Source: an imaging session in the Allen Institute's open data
# Somatostatin cells in V1 single out a patch moving forward against a backward-streaming scene

When a mouse runs, the scene beside it slides from front to back. Anything that moves the other way is probably moving by itself. In the mouse described here, most of the recorded somatostatin (SST) interneurons of primary visual cortex (V1) were excited by just that arrangement: a small patch of dots drifting forward while the dots around it streamed backward. They responded about four times as strongly as to backward flow alone. The mirror image, a backward patch on a forward background, gave no extra response.

This is an odd thing for SST cells to do. They inhibit the dendrites of pyramidal neurons and are usually described as sensors of large, uniform stimuli. They are thought to pool excitation over a wide stretch of cortex and so to suppress responses to anything that continues into its surroundings (Adesnik and colleagues, 2012). With gratings, they respond less when centre and surround disagree, which helps an odd patch stand out (Keller and colleagues, 2020). Here they often favoured the small or the discrepant stimulus, depending on the direction of motion, the cortical area, where the eye pointed and whether the mouse was running.

## The cells and what they saw

A 19-week-old male mouse, head-fixed on a running disc, watched a screen for 69 minutes with no task or reward. Its SST cells expressed the calcium indicator GCaMP6f and were imaged about 9.5 times a second, at two depths between 150 and 295 µm in each of four areas. There were 116 active cell bodies: 22 in V1, 23 in the lateromedial area (LM), 39 in the posteromedial area (PM) and 32 in the rostrolateral area (RL).

Small gratings first mapped receptive fields. Large drifting gratings followed, then two minutes each of grey and black screen. The main experiment was 2,024 one-second displays of bright moving dots on black, half a second apart. Dots filled the screen with uniform motion (the full field), or appeared only in a central patch roughly 20° across, or formed a patch and a background moving in different directions. Coherence, the share of dots moving together, was 100%, 60% or occasionally zero.

Receptive fields in V1 and LM lay on or beside the patch, a median of 10° and 14° from its centre. Those in PM and RL lay roughly 30° away, so these two areas say little about how patch and background interact.

The mouse ran on 28% of trials, and the dots steered its pace with a lag. From about 13–14 cm/s, it reached 17 cm/s just after a forward background and fell to 8 cm/s just after a backward one, as if trying to hold the scene still. Slowing was less specific, since it also followed downward motion and the lone patch. "Backward" means front to back. That label comes from the display convention, and the behaviour fits it.

Responses below are rises in fluorescence from the level at stimulus onset (ΔF/F): 20% means that a cell brightened by a fifth of its baseline.

## V1 cells signal one kind of opposing motion

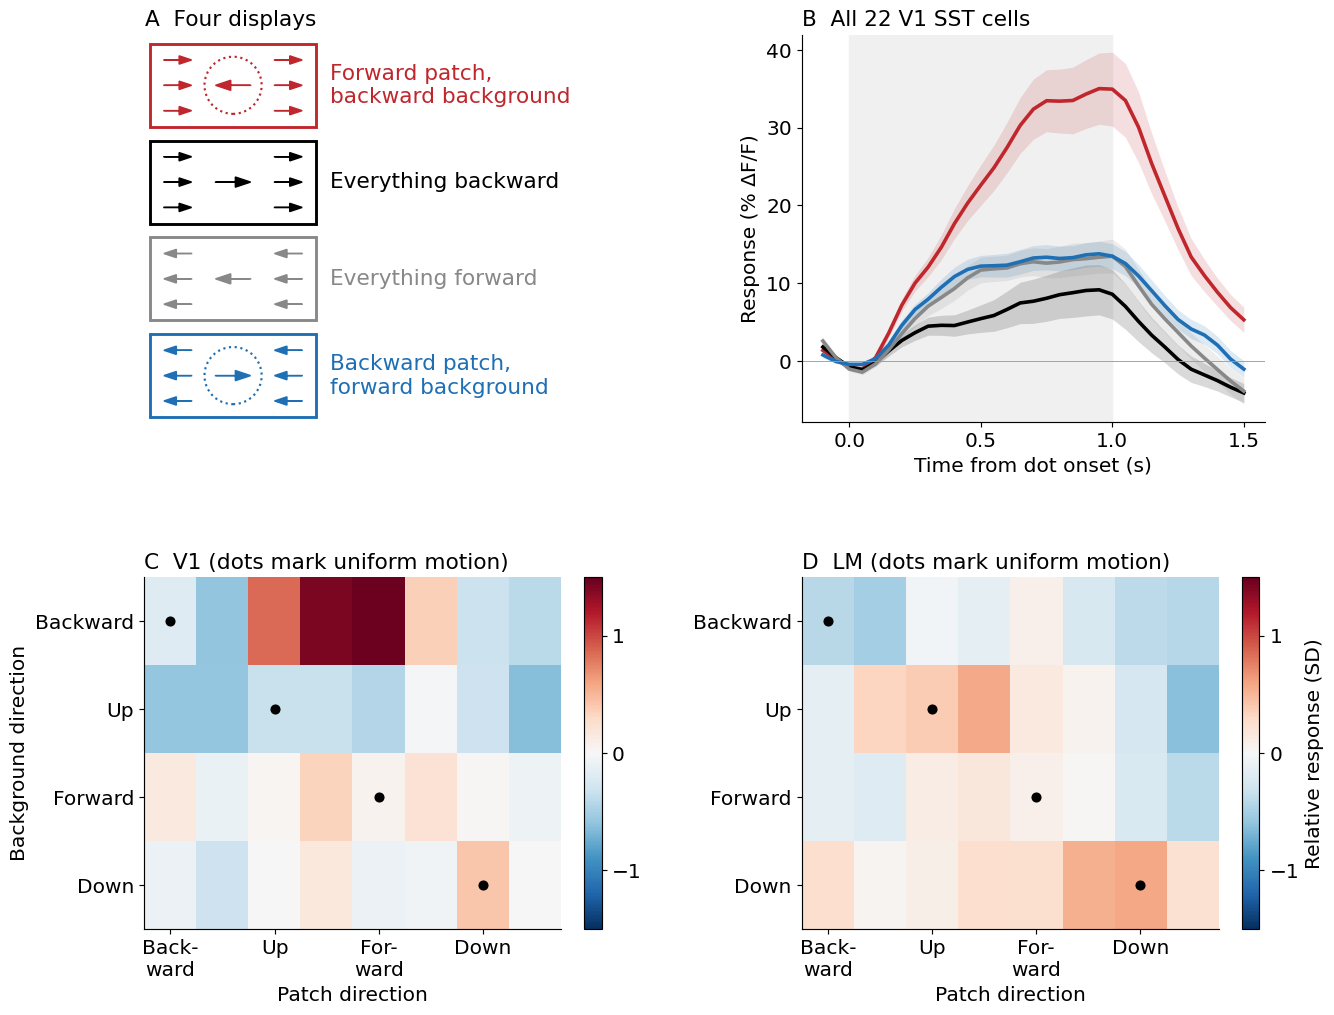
Averaged over all 22 V1 cells, a forward patch on a backward background evoked 27%. Uniform backward motion evoked 7%, uniform forward motion 12% and the mirror arrangement 12% (panels A and B). Upward backgrounds gave about 20%, but nearly all of that came from one intensely responsive cell. On the backward background, 14 cells responded significantly more to a roughly opposing patch than to a roughly aligned one, and one responded less. On the forward background, no cell gained from opposition. On upward and downward backgrounds, no more than three did. Out of 32 combinations of patch and background, 13 cells had their best response to a forward or forward-and-upward patch on backward flow (panel C shows the average preference, with cells weighted equally).

With the mouse at rest, the cells were responding to the combination. The backward field alone gave 2% and the forward patch alone 3%, but together they gave 22%. During running the lone patch was itself a strong stimulus, and the combination did not exceed the sum of its parts. The signal appeared within about 0.2 s and was equally large at depths of 151 and 293 µm. It was much stronger with clean motion: opposing versus aligned patches gave 34% versus 7% at full coherence, but 12% versus 5% at 60% coherence.

Locomotion did not create the preference for opposition, which was present both at rest (18% versus 3%) and during running (37% versus 13%). Average speed and gaze were similar for the two kinds of display. Cells picked on half of the trials showed the effect on the other half. The surrounding mesh of SST processes showed it too, but it remained in the cell bodies after that glow was subtracted in full.

The mechanism is a guess. SST cells draw much of their excitation from nearby pyramidal cells, so they may be reporting a local population that detects motion against the expected flow. Another candidate is the VIP interneuron, which inhibits SST cells. VIP cells in V1 strongly prefer front-to-back motion of faint gratings (Millman and colleagues, 2020). If backward flow recruits them, a forward patch could open a local gap in their inhibition, which would explain why the effect is one-sided. However, those VIP cells responded weakly at rest and were often suppressed by high contrast, so bright dots might not recruit them.

## LM cells mostly favour agreement

LM viewed nearly the same part of the screen, yet its SST cells behaved more as the textbook predicts (panel D). On upward, forward and downward backgrounds, turning the patch against the flow lowered their mean response from 26% to 18%. The loss was largest on the upward background, where 12 of 23 cells were significantly weakened and none was strengthened. The backward background was again the exception, though a mild one: four cells gained from an opposing patch and three lost.

The simplest explanation is that an LM cell sums motion in its preferred direction over a region that includes the patch, so reversing the patch removes some of its drive. Feedback from LM to V1 is known to favour SST cells (Shen and colleagues, 2022), which makes LM a possible source of the V1 signal. The LM cells recorded here give little support to that idea, although the pyramidal cells that carry the feedback were not seen.

## Running and a shift of gaze together favour the small patch

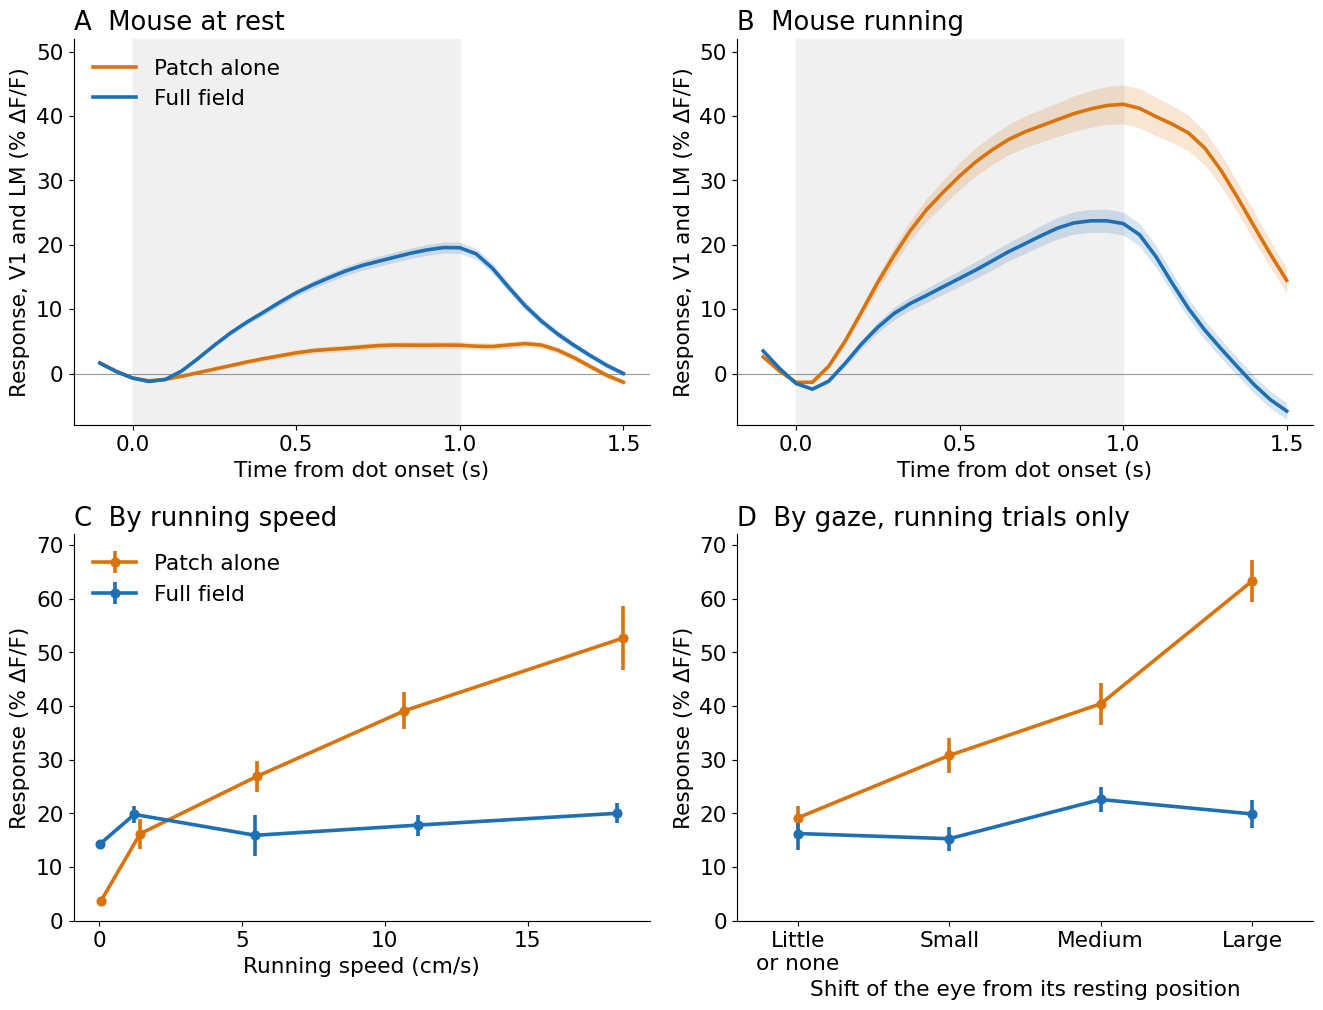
At rest, the 45 cells of V1 and LM preferred the full field to the lone patch, 15% against 4% (panel A). During running the order reversed: the full field gave 19% and the patch 36% (panel B). The patch response climbed steadily with speed and reached 53% on the fastest trials, while the full-field response changed little (panel C). At rest, 10 cells significantly preferred the patch and 26 the full field. During running, 26 preferred the patch and 13 the field. Ten cells switched significantly from field to patch, and none switched the other way.

Calcium left over from the preceding trial makes small responses look smaller, so the tenfold gain is an overestimate. An estimate of firing that discounts this decay gave a sixfold gain for the patch and a 1.7-fold gain for the field, with the same reversal.

Much of the reversal lay in the eye. When the mouse ran, its eye turned and carried the receptive fields towards the centre of the patch, by about 12° in V1 and somewhat less in LM. On running trials with the largest eye shift, the patch gave 63% and the field 20%. With the eye near its resting position they were about equal, at 19% and 16% (panel D). Gaze accounted for 40–50% of the running effect on the patch response, and for most of its further climb with speed once the mouse was running. Running thus raised the patch response to about the level of the field, and better centring probably took it beyond.

The patch also leaves the screen nearly dark, so the cells might simply be responding to running in darkness. However, a brief spell of running while the screen was black raised their activity only a fifth as much as running did during the patch.

Earlier work with gratings found that running boosts SST responses to large stimuli and hardly affects responses to very small ones (Dipoppa and colleagues, 2018). The large gratings here agree: V1 responses were 9% at rest and 43% during running, although about a third of that gap arose because running came early, when responses were larger. The full field of dots largely escaped the boost. One possibility is that running strengthens both the excitation of these cells and a broad inhibition recruited by widespread dots.

## Cells that the dot surround suppresses still respond to large gratings

Across all trials, 16 of the 45 V1 and LM cells preferred the patch and 20 the full field. The patch-preferring cells were strongly suppressed by the surround, falling from 30% to 3% on average over directions. Position explains much of this division. Ten of 15 cells with receptive fields within 10° of the patch centre preferred the patch, against 5 of 22 with fields further out. This matches the finding that SST cells show size tuning when a stimulus is well centred on them (Dipoppa and colleagues, 2018).

These cells did not reject large stimuli in general. Their median response to large gratings was about 45%, against 10% for the cells that preferred full-field dots, a gap that was clear only during running. The cells most suppressed by one screen-filling pattern were thus the ones better driven by another. A plausible reason is that they pool from orientation-tuned pyramidal cells, which a long edge drives together and scattered dots do not. Brightness is a rival explanation, because the full field of dots also lit up a black screen, whereas the gratings replaced grey.

## Dots reveal a direction selectivity that gratings hide

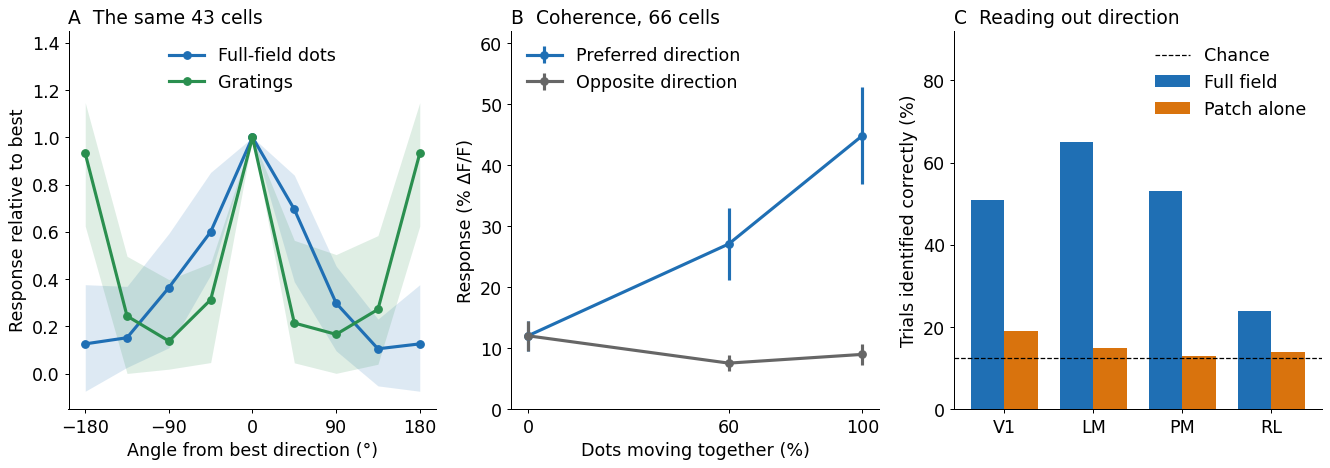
SST cells are reported to be only weakly selective for the direction of gratings (Millman and colleagues, 2020). With full-field dots, 62 of the 116 cells were tuned for direction: 16 of 22 in V1, 20 of 23 in LM, 17 of 39 in PM and 9 of 32 in RL. Fifty-one were tuned when only resting trials were counted, so the mouse's changes of pace do not explain it.

Forty-three cells were tuned to both dots and gratings (panel A). On trials not used to choose the best direction, reversed dots evoked a median of 0.13 of the best response, whereas a reversed grating evoked 0.93. The figure for dots rose only to 0.19 with as few trials as the gratings had, and to about 0.25 when leftover calcium was discounted. The cells cared about the orientation of a grating and the direction of dots, and the two preferred axes were unrelated. The two stimuli may therefore recruit different sets of excitatory inputs, one organised by orientation and one by direction.

Coherence mainly strengthened the preferred response (panel B). In a slightly larger set of 66 direction-selective cells, responses in the preferred direction rose from 12% with incoherent dots to 27% at 60% coherence and 45% at full coherence. Responses in the opposite direction slipped below 10%. The inhibition each cell delivers during visual flow is thus probably specific to its direction.

The lone patch was different. No V1 cell was significantly tuned to its direction, and only about five LM cells showed a weak preference once running and gaze were allowed for. Coherence made no difference to the mean response in V1 or LM. Those two areas together identified which of eight directions the full field took on 67% of held-out trials, but the direction of the patch on fewer than 20%, with chance at 12.5% (panel C shows each area). The patch held only about 14 dots, and its abrupt appearance on black may have swamped the motion signal. Inside a moving background, the direction of the same patch mattered to more than half of the 45 cells.

## Adaptation is modest over seconds, but the patch response fades over minutes

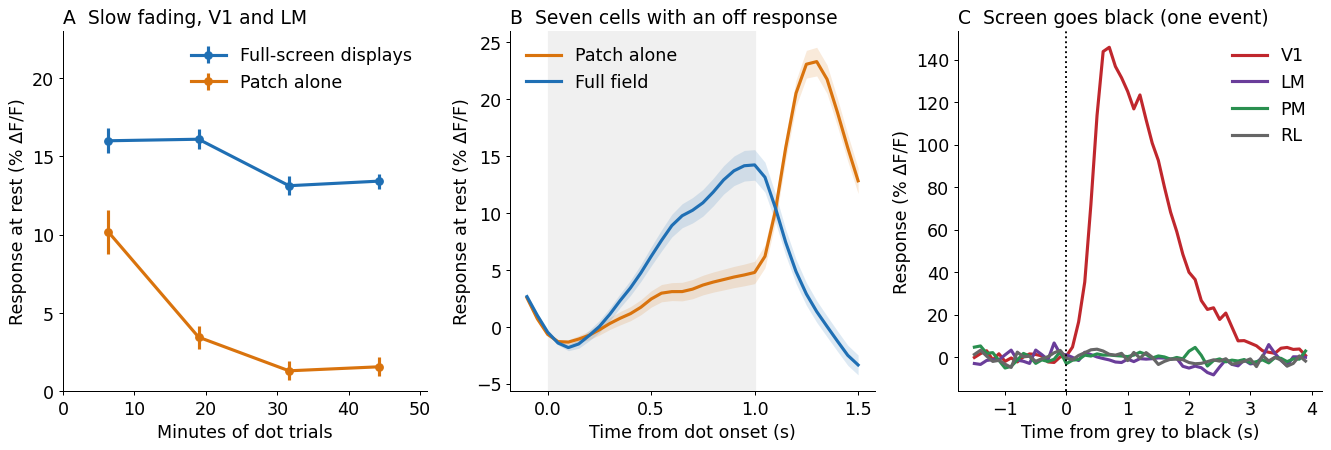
When the preferred direction of a tuned cell came twice in a row, its fluorescence reached a median of 0.97 of the level it reached after the opposite direction. It started from a higher level, however. Allowing for that lingering calcium, the second response was weaker by up to about a quarter.

Slow change was much stronger, and it was selective (panel A). At rest, the patch response in V1 and LM fell from 10% in the first quarter of the dot trials to under 2% in the last, declining in 28 of 32 patch-responsive cells. Responses to screen-filling dots slipped only from 16% to 13%. The patch response during running roughly halved, partly because the eye turned less. The V1 response to opposing motion also halved between the first and second halves.

Bleaching or a drifting focus should have weakened all responses together, and the resting decline persisted at matched pupil size and gaze. Among the dot displays, what faded were the responses to a distinct object, perhaps through habituation of an input that marks such objects as salient. Fading was not unique to objects, though: resting responses to large gratings fell by about two thirds within their two-minute block. Slow adaptation of the retina after the switch to a black background could also contribute.

## Some cells mark endings, and V1 burst when the screen went black

Most cells simply decayed when the dots vanished. Seven V1 and LM cells instead brightened further after the lone patch disappeared, peaking 0.3 s later (panel B). Two LM cells supplied most of this signal. Only one of the seven also rose after screen-filling dots. A rebound from inhibition is one explanation. Another is a response to local darkening that is suppressed when the whole field darkens with it.

The change from grey to black screen produced a far larger event (panel C). Fifteen of the 22 V1 cells, spread over both depths, exceeded anything they had done in the preceding minute and a half. They included nearly all the cells that signalled opposing motion, and few others. The V1 average peaked at about 145% after 0.7 s. Only a handful of the 94 cells in the other areas passed the same test, and the mouse did not run. A general startle should have reached all four areas, so a strong darkening signal arriving in this part of V1 is more likely. It happened only once, and a chance local burst cannot be excluded.

## Neighbours fluctuate together

Once stimulus and running were accounted for, responsive cells less than 100 µm apart at the same depth had a trial-to-trial correlation of 0.25. This fell to 0.10 beyond 200 µm. It was 0.16 for cells lying roughly above one another at the two depths, and 0.06 between areas. Similarity of direction tuning also declined with distance within a depth, though less consistently, and not at all across depths. Neighbours probably share part of a local pool of excitation, though shared background light may inflate the closest correlations.

The V1 cells that signalled opposing motion were spread over about 400 µm, yet had a median correlation of 0.23, against almost zero for other V1 pairs. That is too low for copies of one signal. With their joint burst at darkening, it suggests separate neurons that share an input.

## What this suggests

In this mouse, large gratings drove SST cells in V1 strongly, as expected. But so did something small that stood out: a well-centred lone patch during running, or a patch moving against the flow that running normally produces. The resulting inhibition might limit a strong pyramidal response to an object, or suppress the representation of the background next to it. The recording cannot decide, because it contains no pyramidal or VIP cells. It also samples one small region of each area in one animal, so the contrast between V1 and LM could partly reflect where their receptive fields fell on the patch. The asymmetry was not predicted in advance, and it is the clearest thing to test in other mice: a forward patch should add to the response of V1 SST cells to backward flow, and a backward patch should add nothing to forward flow.

